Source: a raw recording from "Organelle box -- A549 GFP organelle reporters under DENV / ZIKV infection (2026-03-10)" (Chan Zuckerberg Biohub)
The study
Live A549 human lung adenocarcinoma cells, each well carrying one GFP-tagged organelle marker, were imaged in 3D every 6 h on a spinning-disk confocal in two uninfected wells, a Dengue-virus well and a Zika-virus well.

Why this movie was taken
It is one field of an uninfected control well (B4), part of a collection made to follow organelle markers with and without infection; nobody chose it for what it shows. Left panel: GFP-tagged SLC3A2, a plasma membrane marker, as the archive's maximum projection, which may not span the cells' whole depth (gamma 0.7, fixed contrast; the brightest parts can saturate). Right panel: the same field in label-free phase, one plane, reconstructed from brightfield. Scale 0.353 µm per pixel. Four frames only, at 0, 6, 12 and 18 h after the first frame; no virus was added to this well. Cells can move, divide or detach unseen between frames. There is no nuclear or infection channel, and no correction for bleaching, drift or focus was added. Fields of one well may overlap and are not independent replicates.

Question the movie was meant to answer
Without virus, what happens over 18 h to the number, shape and arrangement of the cells and to the distribution and brightness of the SLC3A2 signal, if anything?

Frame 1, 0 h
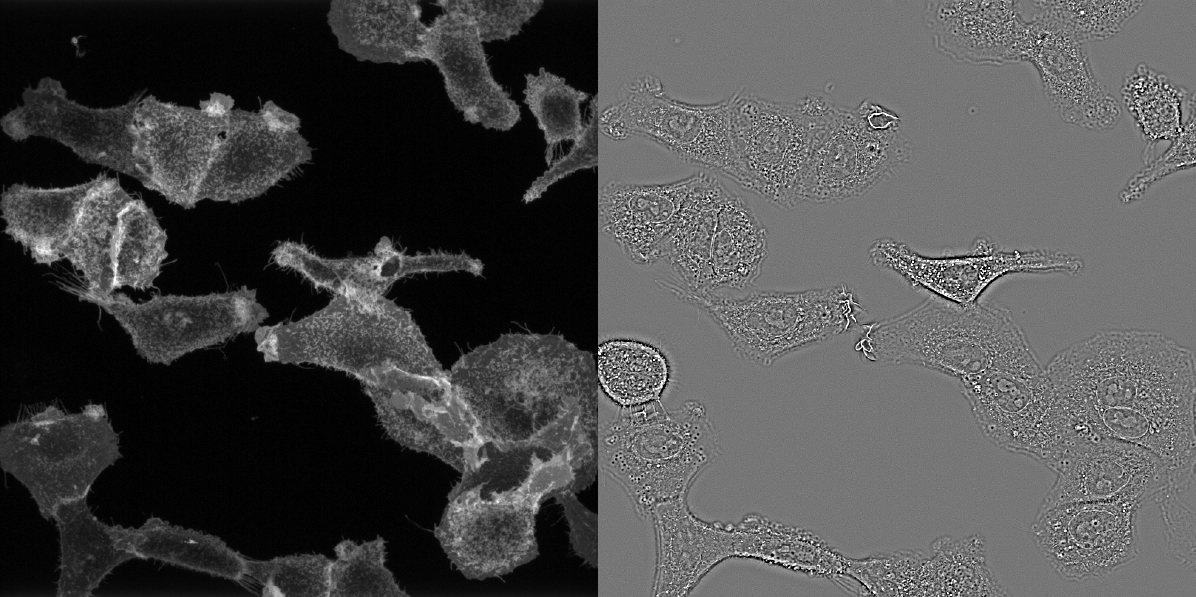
These A549 cells, a lung adenocarcinoma line, carry GFP on SLC3A2 (CD98 heavy chain), a single-pass membrane glycoprotein. In other work it pairs with light chains such as LAT1 and xCT to carry amino acids across the plasma membrane [PMC10562705], and it binds β1 integrins [PMC3386947], tying nutrient uptake to adhesion. With no virus added, the well asks how the cells and this marker change on their own over 18 h of growth and migration.

The cells are sub-confluent, gathered in small islands and chains, with labelled cells over about 42% of the field and ample bare substrate to move or divide into. Most are well spread, with clear nuclei in phase. SLC3A2 outlines the whole surface: short ridges, probably microvilli, stud the upper membrane, and fine protrusions or retraction fibres fringe the edges. It is brightest at ruffles and cell contacts, probably because folded, upright or closely apposed membrane packs more surface into one optical section, so brightness need not mean more protein per area. Two neighbours extend ruffled ends toward each other across a narrow gap, suggesting active motility. One cell has a patch near its centre, perhaps an internal trafficking pool or dorsal folds.

A rounded cell at the left edge shows strongly in phase, anchored by fine fibres and without a clear nucleus, which suggests mitosis, though a dying cell could also round up. It has no SLC3A2 signal even at its rim, where rounded cells in other uninfected wells stay labelled, so it more likely lacks the tag than rises above the projected depth.

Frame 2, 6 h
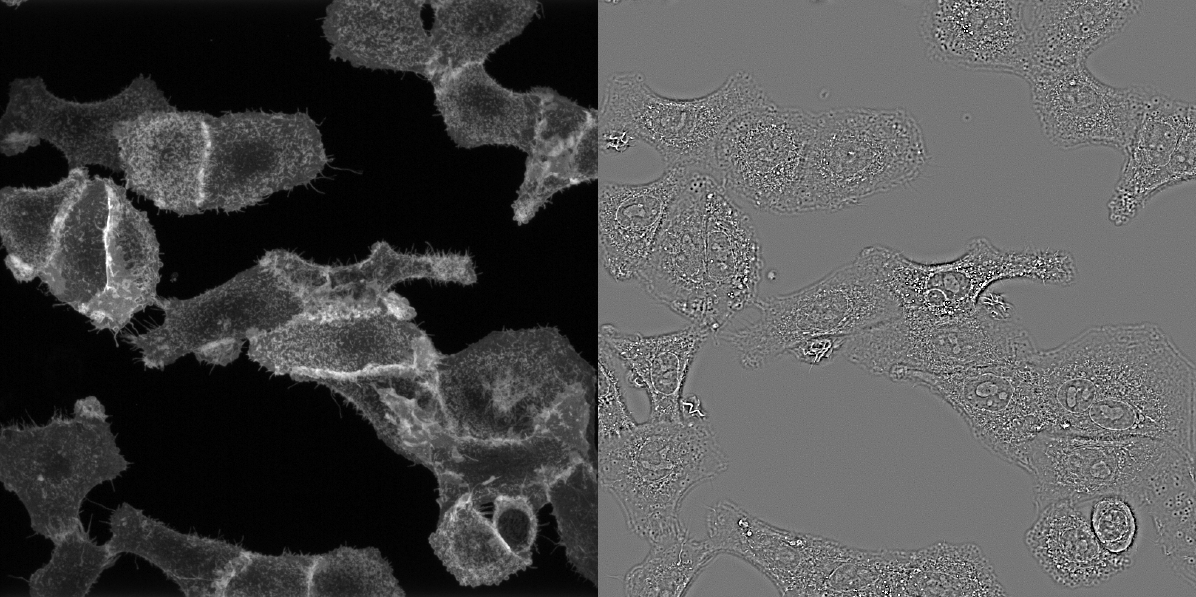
Over these 6 h the cells migrate and consolidate their contacts, and labelled cells grow from about 42% to 50% of the field. The cell that ruffled toward its neighbour at 0 h crosses the gap and joins the central island, still trailing retraction fibres. Near the upper right, two compact cells flatten and join a chain. SLC3A2 now marks straighter, brighter boundaries in several groups, probably because apposed lateral membranes stand upright, so two membranes seen edge-on crowd into each optical section; recruitment to junctions is also possible. In the left-hand trio, the middle cell's upper surface loses most of its short ridges, suggesting microvilli were remodelled as it stretched. Mean SLC3A2 brightness over the labelled area changes little.

The unlabelled round cell at the left edge is gone; two spread cells without detectable SLC3A2-GFP, ruffling and with visible nuclei, occupy its place. This favours a living cell lacking the tag over a dying one. It may have divided into them, but division was not seen and one could have entered from the edge.

A small round cell now presses against a lower-right neighbour where a single cell stood at 0 h, its rim carrying SLC3A2. Phase shows a clear nuclear outline inside it, which favours a recent daughter that has not respread over a cell in mitosis; a detaching cell is still possible.

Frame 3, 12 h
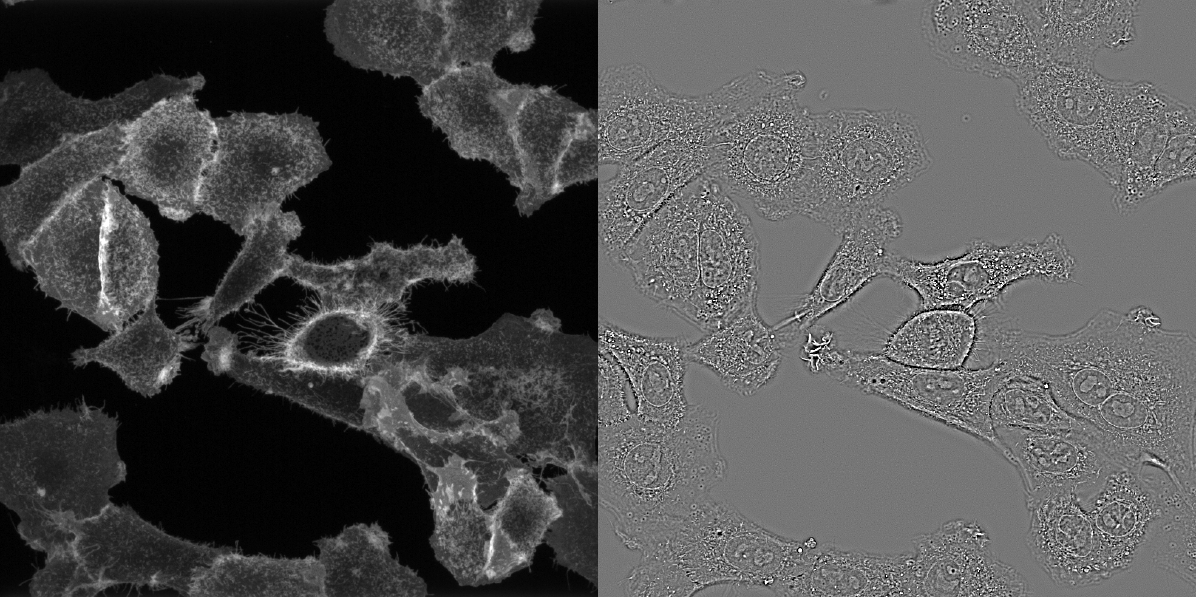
Between 6 and 12 h this uninfected population probably both divides and rearranges. Where the migrating cell had joined the central island, two smaller cells, each roughly half its former footprint, now face each other across retraction fibres. They are most likely its daughters crawling apart, though the division fell between frames. In the island, a cell has rounded up on long, SLC3A2-bearing retraction fibres and shows no clear nucleus in phase, which favours mitotic entry over simple detachment. Its dark centre probably means its dome rises above the projected depth, not that SLC3A2 is lost. Just beneath it, two nuclei lie where one cell's nucleus stood at 6 h, so another division, or a neighbour moving in, has added a cell.

The small round cell at lower right has apparently spread beside its neighbour. Each has one clear nucleus and there is still no third cell, so it was neither detaching nor, probably, about to divide.

Contacts turn over individually. The trio's brightest boundary persists and broadens, while the upper pair's straight boundary becomes jagged with small gaps. The trio's leftmost cell appears to have elongated to reach that pair. A few short ridges return on the middle cell, which stays smoother than at 0 h, so their loss is at most partly reversed. Mean SLC3A2 brightness over the labelled area stays similar.

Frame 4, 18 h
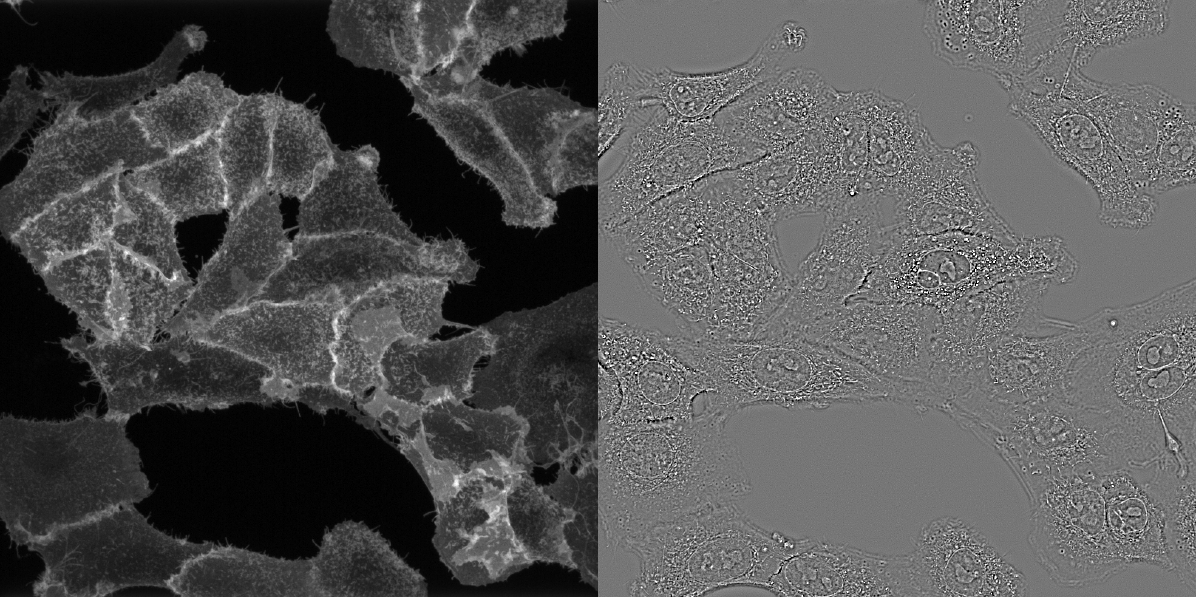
Between 12 and 18 h a burst of probable divisions, followed by respreading, helps knit the central islands into a nearly continuous sheet. The two cells that flanked the trio's brightest boundary are replaced by four compact territories meeting at a cross of new SLC3A2-rich boundaries. The upper pair has likewise become four cells: a new oblique boundary divides the left-hand cell's territory, and a straight one separates two close nuclei in the right-hand cell's. The simplest reading is that all four cells divided nearly in place. Each pair may itself have been sisters, whose cycle lengths are similar in other work [PMC7018508], but their ancestry is unknown. Where the rounded cell stood on its retraction fibres, two flat cells now share a jagged boundary. They are probably its daughters, supporting mitosis. None of these divisions was seen, and neighbours could have moved in. The ridged, labelled surfaces there fit the earlier dark centre being a depth effect.

Spreading cells close most of the central space, leaving two small gaps. Smooth bright patches with sharp edges probably mark lamellae overlapping neighbours. The trio's old boundary does not simply fragment: new daughter contacts replace it, so junctional signal is redistributed. SLC3A2 remains mainly at the surface. Across 18 h, labelled cells grow from about 42% to 67% of the field while their mean brightness changes by less than a tenth; these uninfected cells stay motile, appear to proliferate and gain contacts, while marker distribution follows membrane geometry.

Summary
SLC3A2 (CD98 heavy chain) is known to support amino acid transport and integrin signalling at the plasma membrane. Here it also reports how uninfected A549 cells fold, stretch and join their surfaces. At 0 h the cells form separate islands and chains, with SLC3A2 over surface ridges, edge protrusions and contacts. By 6 h a migrating cell has joined the central island, several groups share straight, bright boundaries, and a small round cell at lower right is probably a recent daughter. At 12 h two likely daughters crawl apart, and another cell rounds up on labelled retraction fibres, probably for mitosis. Contacts behave individually: the left trio's strongest boundary broadens while the upper pair's becomes jagged. By 18 h two flat cells stand where the rounded one was, the upper pair has become four cells, and so have the two cells beside the trio's bright boundary, which gives way to a cross of new contacts. Central groups form a nearly continuous sheet with small gaps. Growth, motility and contact remodelling thus reshape the label's pattern with little change in mean brightness.

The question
The movie answers it partly. Cell number rises: probable divisions appear in every interval and are most numerous from 12 to 18 h, when five cells appear to have been replaced by ten. Cells crossing the field edges and the 6 h gaps prevent a reliable division count. Labelled cells grow from about 42% to 67% of the field, and three other uninfected fields show similar growth. All four frames show motility and shape change; the 0 and 18 h frames show most clearly that separate islands become a larger, more connected sheet. SLC3A2 stays mainly at the surface, while its bright boundaries form, strengthen and are replaced. Mean signal over the labelled area falls by about 7%, within the rises and falls of the other uninfected fields. Almost nothing saturates, but maximum projection and uncorrected bleaching or focus rule out conclusions about protein amount. One field cannot represent the well, and some cells carry no detectable tag.

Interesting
1. The large cell at the right keeps two touching nuclei in all four frames, recognisable by their nucleolus shapes, with no SLC3A2 boundary between them, while neighbours appear to divide. It is probably binucleate, after failed cytokinesis or cell fusion. Confidence is fairly good, though tightly overlapping cells could look similar. A similar large cell persists in another uninfected well. A DNA dye, a cytoplasmic label and frequent imaging would test this.

2. The rounded cell at 12 h keeps SLC3A2 along its long retraction fibres. CD98–integrin complexes there might help daughters respread: renal cancer cells with little CD98hc spread poorly and need its cytoplasmic, integrin-binding part to recover [PMC3879186]. The labelled fibres are clear; the function is a guess, since any membrane protein might mark them. Compare a neutral membrane marker, stain active β1 integrin, and test respreading with integrin-binding-deficient SLC3A2.

3. Smooth, sharp-edged bright patches recur in the central and lower-right island, notably at 0, 12 and 18 h. They probably mark overlapping lamellae thin enough to share one optical section, though ridge-poor, SLC3A2-rich domains are possible. Some patches fit two stacked cells, but others, as in the central island at 12 h, are brighter than the flat surfaces beside them would give together, so confidence in overlap alone is only moderate to low; a brighter-expressing cell on top could also explain it. Full z-stacks with mosaic two-colour cells would separate the layers, and a neutral membrane marker would test enrichment.

